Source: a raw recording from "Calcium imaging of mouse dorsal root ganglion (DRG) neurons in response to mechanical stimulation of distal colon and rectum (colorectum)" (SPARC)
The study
The authors image whole DRGs (T12 to S1) ex vivo, still connected to the distal colon and rectum, in warm Krebs solution. They apply mechanical stimuli, then chemicals, to the colorectum to characterize its sensory neurons and locate them among ganglia.

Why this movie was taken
It is one of many recordings in that survey, not chosen for what it shows. It films the L5 ganglion of mouse 20200701 (female, 29.7 weeks, saline group). VGLUT2 sensory neurons express GCaMP6f, brighter when calcium rises; widefield. The stimulus, read from the file name, is probably graded distension (steps from 15 to 60 mmHg); onset times are not recorded. Only a small share of the neurons serve the colon. Top: fluorescence as deposited, reduced in size. Bottom: same field, aligned, each spot's rise over its baseline relative to its surroundings (black none, white 4%), lightly smoothed in space and time. It hides field-wide changes; focus shifts, movement or debris can light it up, and rings or crescents are probably dust. 175 frames, one in 12 of 2100, about 35 s (timed from this mouse's other recordings); brief events can be missed. Scale unknown.

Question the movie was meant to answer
Do any neurons in this ganglion change their calcium signal during the recording, and if so which and when?

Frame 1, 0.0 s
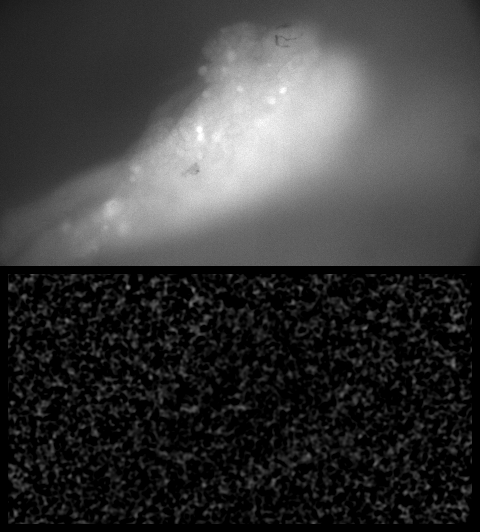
The L5 dorsal root ganglion houses the cell bodies of sensory neurons, each sending one axon branch to the periphery and another toward the spinal cord. In colonic afferents, stretching the gut wall normally opens mechanically gated channels in the endings, and the resulting spikes travel along the axon. When spikes invade the soma, voltage-gated calcium channels open, calcium enters, and GCaMP6f in the VGLUT2 neurons brightens, then fades as calcium is pumped out. Distension, the probable stimulus here, therefore asks which somata receive input from the colorectum. Few should, because most L5 neurons are known to serve skin, muscle and other tissues of the hindlimb.

At the start the ganglion appears to be at rest. Rounded somata stand out along one edge and toward the tapered end, where the ganglion probably narrows into its nerve or root, while the rest merges into a haze from out-of-focus cells. A few somata are much brighter than their neighbours, but one frame cannot tell high resting calcium from strong GCaMP6f expression, sharper focus or a damaged cell. The rise map shows only fine grain across tissue and empty bath alike, with no soma-sized spot on these cells, so no neuron is detectably responding yet.

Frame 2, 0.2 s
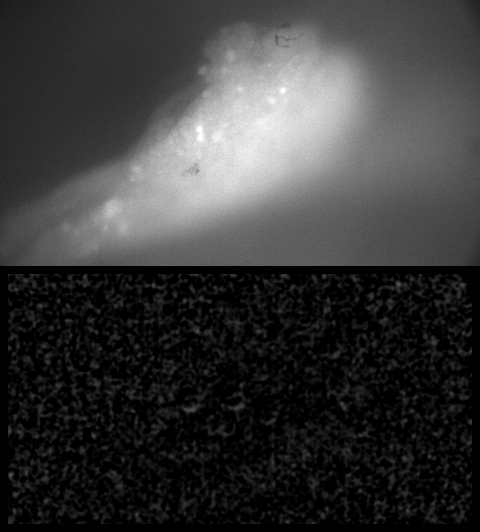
The L5 neurons remain at rest as far as this frame can show. The bright somata along the ganglion's edge and near its tapered end keep the same relative brightness, and none gains a filled, soma-sized spot in the rise map. GCaMP6f can begin to brighten within tens of milliseconds of a spike burst, so 0.2 s could have been enough to reveal the start of a strong response. Weak or single-spike activity could still be lost in the haze of out-of-focus cells.

A few faint arcs lie across the middle of the ganglion, two of them already hinted at in the first frame. They are thin, curve the same way and do not fill a cell body, so they probably come from dust or slight tissue movement rather than calcium entering neurons. Either colonic input has not yet begun, or it is not reaching the visible somata strongly enough to detect.

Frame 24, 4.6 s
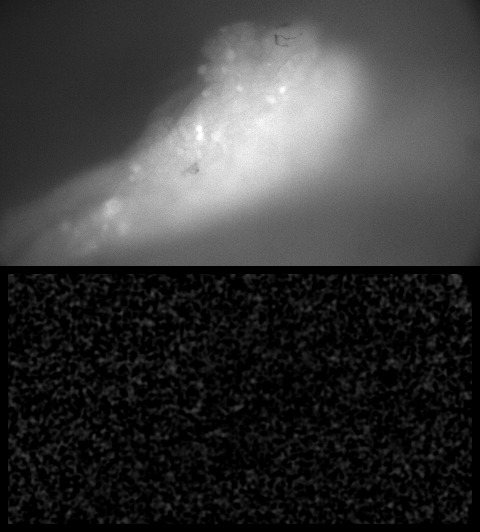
The L5 neurons stay quiet through the first 4.6 s, most of it probably with the colorectum still unstretched. No soma along the ganglion's edge or near its tapered end develops a filled spot that rises and then fades, and the brightest cells keep their rank. In an earlier study with this kind of preparation, one spike usually raised somatic GCaMP6f by more than 3% and recovery took 1 to 2 s [PMC6513768], so spikes in sharply focused cells should mostly have shown; blurred or deeper cells could still be missed. The steady brightness of the few bright somata favours stable differences in expression, focus or resting calcium over ongoing firing.

At the very end, at about 4.5 s, the whole ganglion begins to shift, and the mid-ganglion arcs weaken with it without filling a cell, which marks them as dust or movement rather than calcium entry. The same shift starts at nearly the same time in this mouse's two other L5 recordings. The attached colorectum is therefore probably tugging on the ganglion as the first pressure step begins, although no pressure record confirms it.

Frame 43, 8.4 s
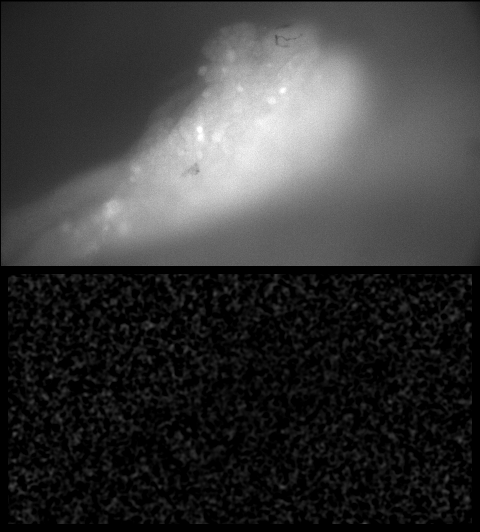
The L5 neurons show no detectable calcium response between 4.6 and 8.4 s, although the colorectum is now probably being stretched. The whole ganglion moves over the first second or so and then stays displaced, by roughly a quarter of a bright soma's width. A pull that arrives quickly and is then held is what a pressure step in the attached gut could produce, and the earlier study from such a preparation used 5 s steps starting at 15 mmHg [PMC6513768].

Through this hold the somata along the edge and near the tapered end keep about the same relative brightness, and none gains a filled spot that lasts from one sampled frame to the next. The mid-ganglion arcs have faded into the grain, as expected of dust that now lies over different tissue.

Silence at the lowest pressure would not be surprising: all seven colorectal afferents found in L5 in that study had high thresholds [PMC6513768]. Equally, the visible cells may serve other tissues, or responding somata may lie deeper in the out-of-focus haze.

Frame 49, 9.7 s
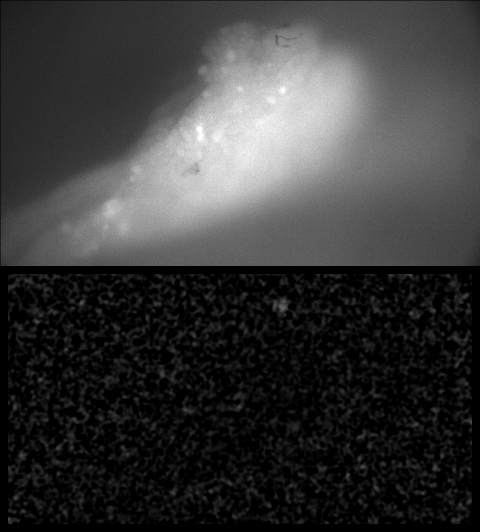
A neuron near the ganglion's blunt end, beneath the dark, thread-like material on its surface, probably begins to take up calcium. Its signal is barely detectable at 9.3 s, present at 9.5 s and clearer by 9.7 s, a speed that fits spikes invading the soma and GCaMP6f beginning to report them. The spot looks patchy, and no distinct soma can be seen under the thread, so the cell itself remains hidden.

The rise comes just as the ganglion springs part of the way back, between about 9.3 and 9.7 s, which is probably the release of the first pressure step. Faint streaks reappear in mid-ganglion at the same moment because of that movement. Movement is therefore a rival explanation, but this site did not light up when the ganglion moved by a similar amount at 4.6 s.

If release is the right reading, the cell starts as stretch ends rather than as it begins, which would be unusual for a stretch-activated afferent. The bright somata along the edge and near the tapered end show no detectable response.

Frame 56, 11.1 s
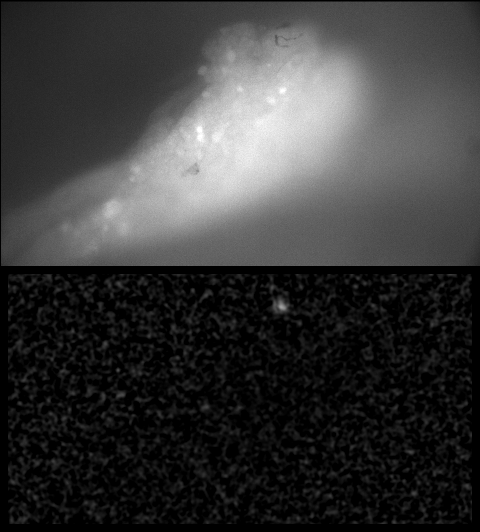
The neuron beneath the dark thread near the ganglion's blunt end keeps firing. Its signal climbs to about 10.1 s, dips slightly near 10.5 s and recovers by 11.1 s, becoming rounder and about soma-sized. GCaMP6f in DRG somata usually recovers within 1 to 2 s of a spike [PMC6513768], so a level held for a second with a dip in it means that fresh spikes keep bringing calcium in.

For most of this time, from about 9.7 to 10.9 s, the ganglion sits still and only slightly displaced, as between two pressure steps. The signal keeps changing without any shift to match, which argues against the thread merely moving over the tissue. It also argues against sustained stretch as the drive, because the cell fires through what is probably a pause in distension; input from another tissue or spontaneous firing fits better.

At 11.1 s the ganglion shifts again, probably with the onset of the second step. No other neuron convincingly responds yet, although a faint rise is just becoming visible next to the two very bright somata in mid-ganglion.

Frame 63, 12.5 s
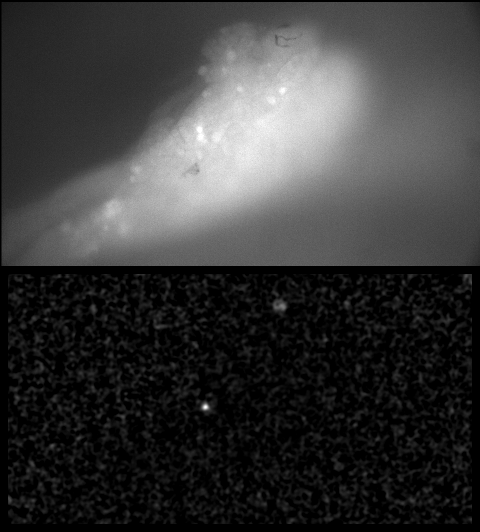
A second neuron now takes up calcium in mid-ganglion, just beside the lower of the two very bright somata near the edge. It rises in two stages, first from 11.1 to 11.5 s and again from 11.9 to 12.3 s, reaching about 5% above baseline. Two stages suggest at least two spikes or short bursts, the second adding calcium before the first is cleared. The spot is round, filled and tighter than the first, as expected of a soma in better focus, and its centre lies nearly one soma width from the bright cell.

The climb starts as the ganglion shifts at about 11 s, so the onset of the second pressure step may have driven this cell. The shift itself cannot explain the signal: the ganglion is nearly in its new position by 11.5 s and then holds still while the signal goes on changing.

Meanwhile the cell beneath the surface thread brightens to a new peak near 11.9 s and dims clearly by 12.5 s, again without movement. Further spikes followed by slowing entry explain this better than shading by the thread.

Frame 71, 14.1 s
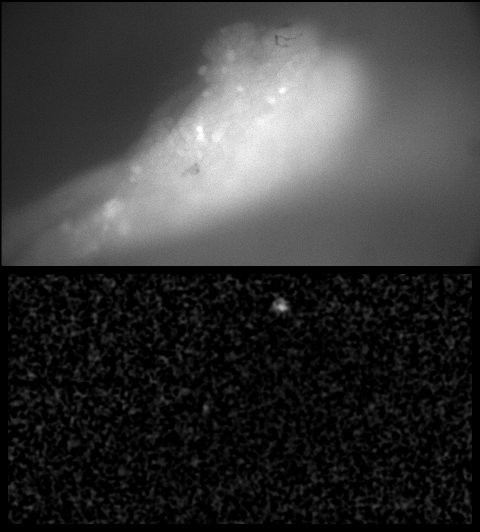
The neuron beneath the surface thread has probably fired a second bout of spikes. Its calcium signal sinks into the background by 13.3 to 13.5 s, then returns in the same place, plain by 13.9 s and brighter at 14.1 s than it was at 12.5 s. The first bout therefore ended, calcium was cleared, and new spikes then invaded the soma. The mottled look comes from the thread shading the cell, but the thread does not make the signal: the ganglion holds one position, probably throughout the second pressure step, while this signal disappears and comes back.

The mid-ganglion neuron does the opposite, fading from 12.5 s to a faint remnant by 14.1 s. The stretch is probably still held, so if the step onset drove this cell, it adapted within about a second. A short train of spikes unrelated to stretch would look the same.

Because the two cells change out of step while the tissue is still, neither movement nor one shared input explains both. No other soma detectably joins them.

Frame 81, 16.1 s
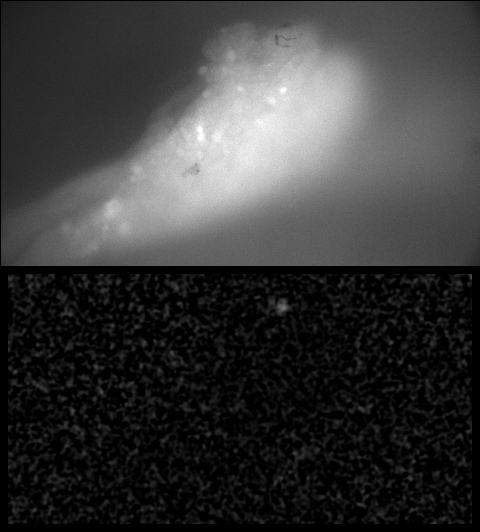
The neuron beneath the surface thread completes the rise of its second calcium signal and begins to recover. It peaks at about 14.5 to 14.7 s, its brightest so far, then dims steadily from 14.9 s and is faint but still detectable at 16.1 s. The roughly one-second climb and slower fall fit a train of spikes that slows, after which pumps clear calcium from the soma and GCaMP6f releases it. Its recovery begins a second or more before the ganglion springs back at 16.0 to 16.1 s, probably the release of the second pressure step, so the end of stretch did not end this bout.

The mid-ganglion neuron recovers slowly. A trace of about 1% persists in the same compact place to 16.1 s, so either a few late spikes kept arriving or its calcium clears slowly. It does not join this second bout.

A held step could still drive both cells if their thresholds or adaptation differ, but bouts that start and stop while the pull is constant make spontaneous or unrelated input at least as likely. No other soma detectably responds, so activity remains sparse.

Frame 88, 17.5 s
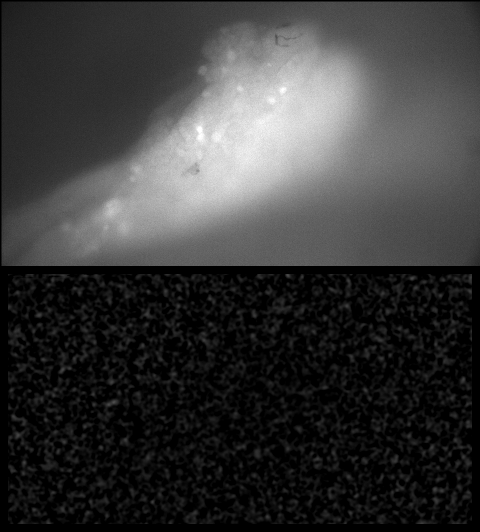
The neuron beneath the surface thread finishes its second bout in an uneven tail. Its calcium signal falls to about 16.5 s, recovers slightly to 16.9 s, then weakens and is lost in the background by 17.5 s, almost 3 s after the peak. The small late rise suggests that one or a few more spikes reached the soma, which explains the long tail better than slow clearance alone.

This late rise comes while the ganglion rests, little displaced, in what is probably the pause between the second and third pressure steps. The cell is again active without sustained stretch, and without a movement that could shift the thread over it.

The mid-ganglion neuron's last trace fades during the same pause, and no other soma detectably responds; a tiny elongated speck near the tapered end at 17.5 s is too brief and weak to call. The visible ganglion is essentially back at rest at 17.5 s, just as it begins to shift again.

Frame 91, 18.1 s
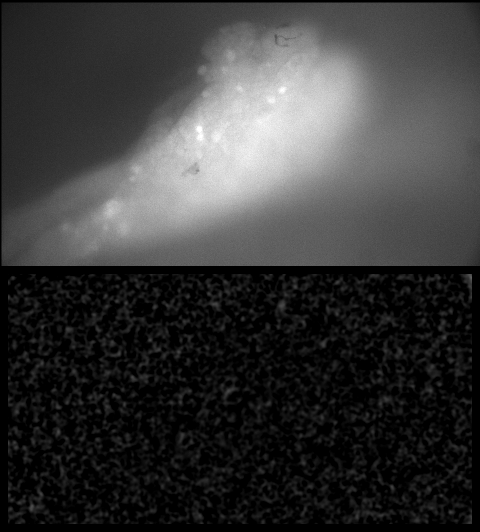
The colorectum is probably being stretched for the third time, because the whole ganglion shifts between 17.5 and 17.7 s, further than before, and then holds still. A thin mid-ganglion arc and a faint patch over bath in the field corner return with this movement, so neither is neuronal.

The neuron beneath the surface thread gives a weak third rise, present at 17.7 s, clearest at 17.9 s and already weaker by 18.1 s. Its onset with the shift makes it doubtful. However, it fades while the ganglion keeps its new position, and earlier shifts did not light this site by themselves, so a spike or two is somewhat more likely than shading by the thread. Stretch could have triggered it, but this cell has fired without stretch before.

The mid-ganglion neuron beside the bright somata stays silent, and no other soma detectably takes up calcium. The speck noted at 17.5 s lies beside the ganglion rather than on a soma and soon disappears, so it was not neuronal.

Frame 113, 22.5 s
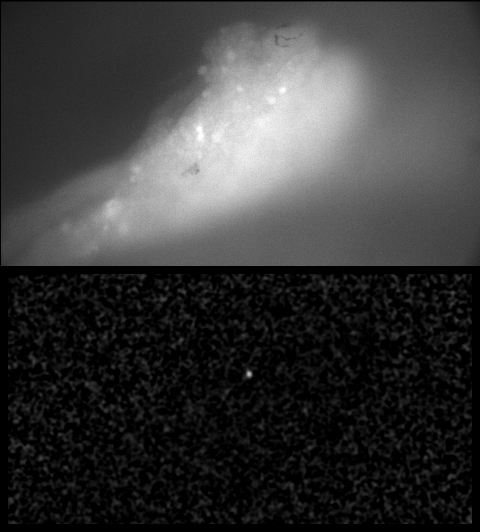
A third neuron, in mid-ganglion between the two pairs of bright somata, fires rhythmically and gives the clearest calcium signal so far. Its calcium jumps four times, at about 18.5, 19.5, 20.7 and 21.9 s, each jump completed within a sampled frame or two and followed by partial recovery. In an earlier study of this kind, single spikes in DRG somata usually raised GCaMP6f by more than 3%, stayed separable up to 4 Hz and summed above 0.5 Hz [PMC6513768]. Each jump is therefore probably one spike or a short burst, about once a second. Successive peaks climb from about 3% to 7% because calcium is not fully cleared between them.

The signal stays compact, round and in one place, while the ganglion holds the displacement it took at 17.7 s. All four jumps fall within this hold, so slow, repeated firing during the third pressure step is an attractive reading; a spontaneously bursting cell could coincide by chance. By 22.5 s the signal is falling again, as the ganglion moves back. The mid-ganglion cell beside the bright pair stays silent and the thread-covered cell's weak rise dies away, so activity remains sparse.

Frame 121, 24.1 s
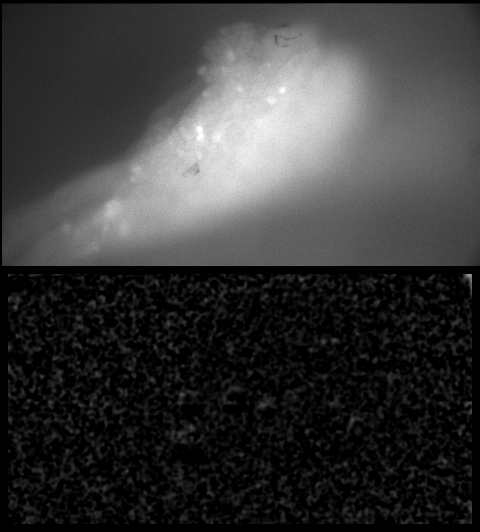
The third neuron stops firing and recovers. No fresh jump interrupts the fall of its calcium signal, which fades with a time constant of about 0.7 s to a trace at 23.1 s and the background by about 23.5 s. This is the same pace at which it recovered between its earlier jumps, so it is the cell's ordinary clearance after a last spike or burst rather than an unusually sudden collapse.

The ganglion springs back at 22.4 to 22.7 s, probably as the third pressure step is released, and the next jump, due at about 23 s from its earlier rhythm, never comes. That suits an afferent that fires only while stretch is held, although one coincidence cannot prove it.

No other neuron takes over. From about 23 s a faint, uneven patch grows beside the dark material in mid-ganglion, paired with a darkened area, so that material is probably moving over the tissue. At 24.1 s the whole ganglion shifts once more, further than in any earlier step, and smears and the bath corner light up with it; the fourth and strongest stretch has probably begun.

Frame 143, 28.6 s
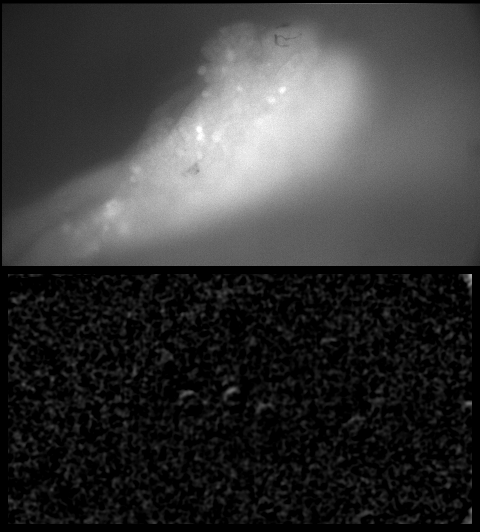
The visible L5 neurons show no detectable calcium response from 24.1 to 28.6 s, although the colorectum is probably under its strongest stretch. The whole ganglion moved at 24.1 s and stays displaced, by a little over half a bright soma's width and more than in the three earlier steps. Because this mouse's two other L5 recordings show the same series of four growing shifts at nearly the same times, gut distension pulling on the connected nerve is much likelier than drift.

None of the three earlier sites regains a filled spot. An afferent excited by a lower pressure should usually fire again at a higher one, so the third neuron's silence weakens the case that stretch drove it, unless its ending had adapted or lost sensitivity.

The hollow mid-ganglion arcs, curved the same way, sharpen by 24.9 s and persist to 28.6 s, as dust that no longer lines up with the displaced tissue would do. The patch beside the dark mid-ganglion material fades, returns around 27.2 s and is lost again by 28.6 s without becoming soma-shaped, which also suits movement.

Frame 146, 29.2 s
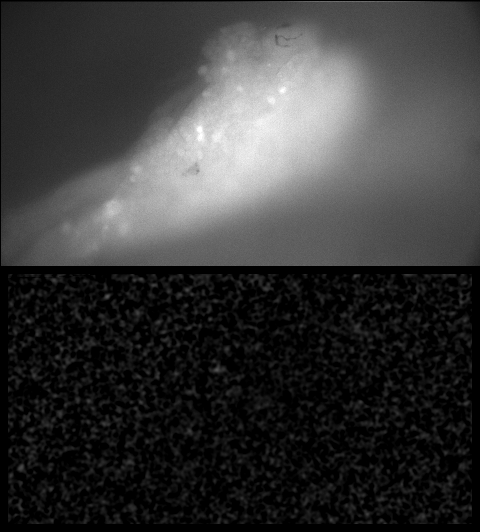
A fourth neuron, in mid-ganglion between the very bright pair near the edge and the blunt end, probably fires once or in a brief burst. A compact spot is absent at 28.6 s, at full strength by 28.8 s, about 2.6% above baseline, and already fading by 29.2 s. An abrupt rise with an early, gradual fade is what one spike or a few would produce, unlike the third neuron's repeated jumps. The spot lies four to five soma widths from that neuron, so it is a different cell.

The ganglion is still in its displaced position at 28.8 and 29.0 s and springs back only by 29.2 s, when the mid-ganglion arcs and the patch over bath disappear. The spot therefore appears before the movement, and a shifted bright cell does not explain its onset. As a single small event it remains less secure than the third neuron's signal.

If the shift marks the fourth pressure step, this cell fires almost 5 s into the strongest stretch, just before release. A very late response to noxious pressure is possible, but so is one spontaneous spike. No other soma detectably responds.

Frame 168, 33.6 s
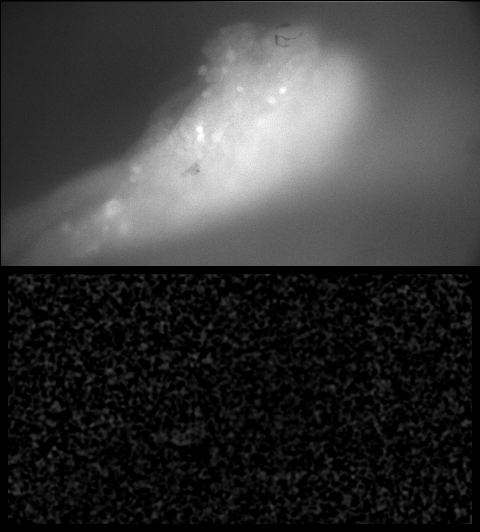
The visible L5 neurons return to rest and stay there through 33.6 s. The brief signal near 29 s fades over about a second and is barely distinguishable by 30.0 s, the pace expected as calcium from one or a few spikes is cleared. None of the three earlier sites regains a filled spot, and the bright somata keep about the same relative brightness.

The ganglion now sits nearly still, close to the position it held between earlier steps, with no further shift. Distension has therefore probably ended, and the quiet shows no lasting after-discharge in the visible cells.

The only lasting change is a faint, ragged patch at the dark mid-ganglion material, present from 30.0 s with a darkened area beside it. It wavers and spreads sideways by 33.6 s rather than rounding into a soma and decaying. This is the same pairing seen near 24 s, so the material has probably shifted again over the tissue. A weakly firing cell beneath it cannot be excluded, but calcium entry would not explain the paired dark area.

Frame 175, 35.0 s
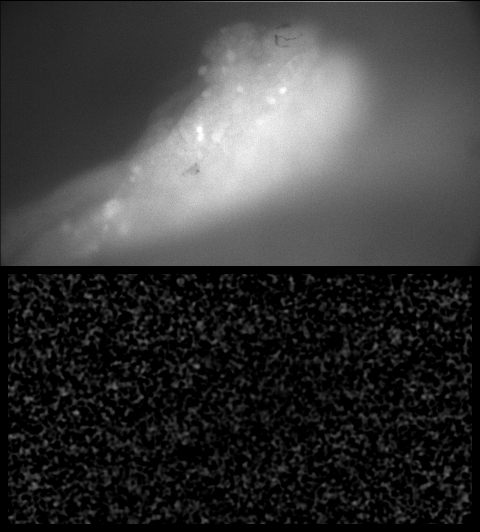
The visible L5 neurons end the recording at rest. From 33.6 to 35.0 s no soma gains a filled spot that rises and decays, and none of the earlier sites fires again. The patch at the dark mid-ganglion material draws in somewhat by 34.2 s and persists to 34.8 s, but it keeps its darkened partner, so a slight shift of that material still explains it better than calcium entry. Its loss at 35.0 s is not a recovery to interpret, because the grain strengthens everywhere, bath included, probably where the smoothing runs out of frames.

Over the whole movie, the third neuron, with four jumps from 18.5 to 21.9 s, is the firmest response. The cell beside the bright pair (about 11 to 16 s) and the cell under the surface thread (about 9.5 to 17.5 s) are also well supported, and the single event near 29 s is probable. The ganglion's four shifts probably mark pressure steps, but no cell fires in step with all of them or with the strongest ones only, so stretch is not shown to drive any of these cells.

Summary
The L5 ganglion holds sensory somata whose axons carry spikes from peripheral endings toward the spinal cord. Spikes that invade a soma open voltage-gated calcium channels; GCaMP6f in VGLUT2 neurons brightens, then dims as calcium is cleared. The whole ganglion shifted and held four times, by growing amounts, at about 4.5 to 9.4, 11 to 16, 17.5 to 22.4 and 24 to 29.1 s. This mouse's other two L5 recordings show the same series, and the earlier study used four 5 s pressure steps [PMC6513768], so the shifts probably mark distension pulling on the ganglion. Most visible somata stayed at rest. A neuron beneath a dark surface thread near the blunt end rose from 9.5 s, peaked near 11.9 s, fell to background by 13.5 s, peaked again at 14.5 to 14.7 s and was gone by 17.5 s, with a weak doubtful rise at 17.9 s. A second, beside one very bright mid-ganglion soma, rose in two stages from 11.1 s, was highest at 12.3 to 12.5 s and faded slowly to about 16.5 s. A third, in mid-ganglion, jumped four times, at about 18.5, 19.5, 20.7 and 21.9 s, and recovered by about 23.5 s. A fourth probably fired once, at 28.8 s. The ganglion ended at rest.

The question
Yes: three neurons very probably changed their calcium signal, and a fourth probably did. The third neuron is the clearest (18.5 to 23.5 s). The cell beside the bright pair (about 11.1 to 16.5 s) and the cell beneath the thread (9.5 to 17.5 s) are well supported, because both signals rose and fell while the ganglion held still; a signal at the thread-covered site also appears in another recording of this ganglion. The fourth is a single event (28.8 to about 29.6 s). Whether colorectal distension drove any of them is not shown. The second cell began with the probable second step and the third fired only within the third, but neither fired in the stronger fourth, and the thread-covered cell fired between steps. Silent cells may have fired too weakly or too deeply to detect.

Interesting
1. The responses did not follow the pressure steps as a threshold would predict. Distension-sensitive afferents of the earlier study, including all seven found in L5, responded at every pressure above threshold [PMC6513768], whereas here no cell did. The thread-covered cell also fired at different times relative to the shifts in another recording. Spontaneous firing or input from other tissues fits better, though adaptation is possible; about 5% of DRG neurons fluctuated without stimulation in vivo [PMC5898788]. I am fairly sure of the timing, not its cause. Repeats with logged pressure, and with the colonic nerve blocked, would test it.

2. The third neuron fired about once a second, and its peaks grew from about 3% to 7%. Each jump is probably one spike or a short burst, summing because clearance (time constant about 0.7 s) was incomplete. The second cell and the thread-covered cell's second bout faded about twice as slowly, from tapering firing or slower clearance. Full-rate imaging with electrically evoked, matched spike trains would separate these.

3. None of the brightest somata showed a detectable response, so brightness at rest did not predict activity. They may express more GCaMP6f, hold high resting calcium or be damaged. The lack of response is fairly clear, its cause unknown. Nerve stimulation, ratiometric calcium imaging and a viability dye would distinguish these.

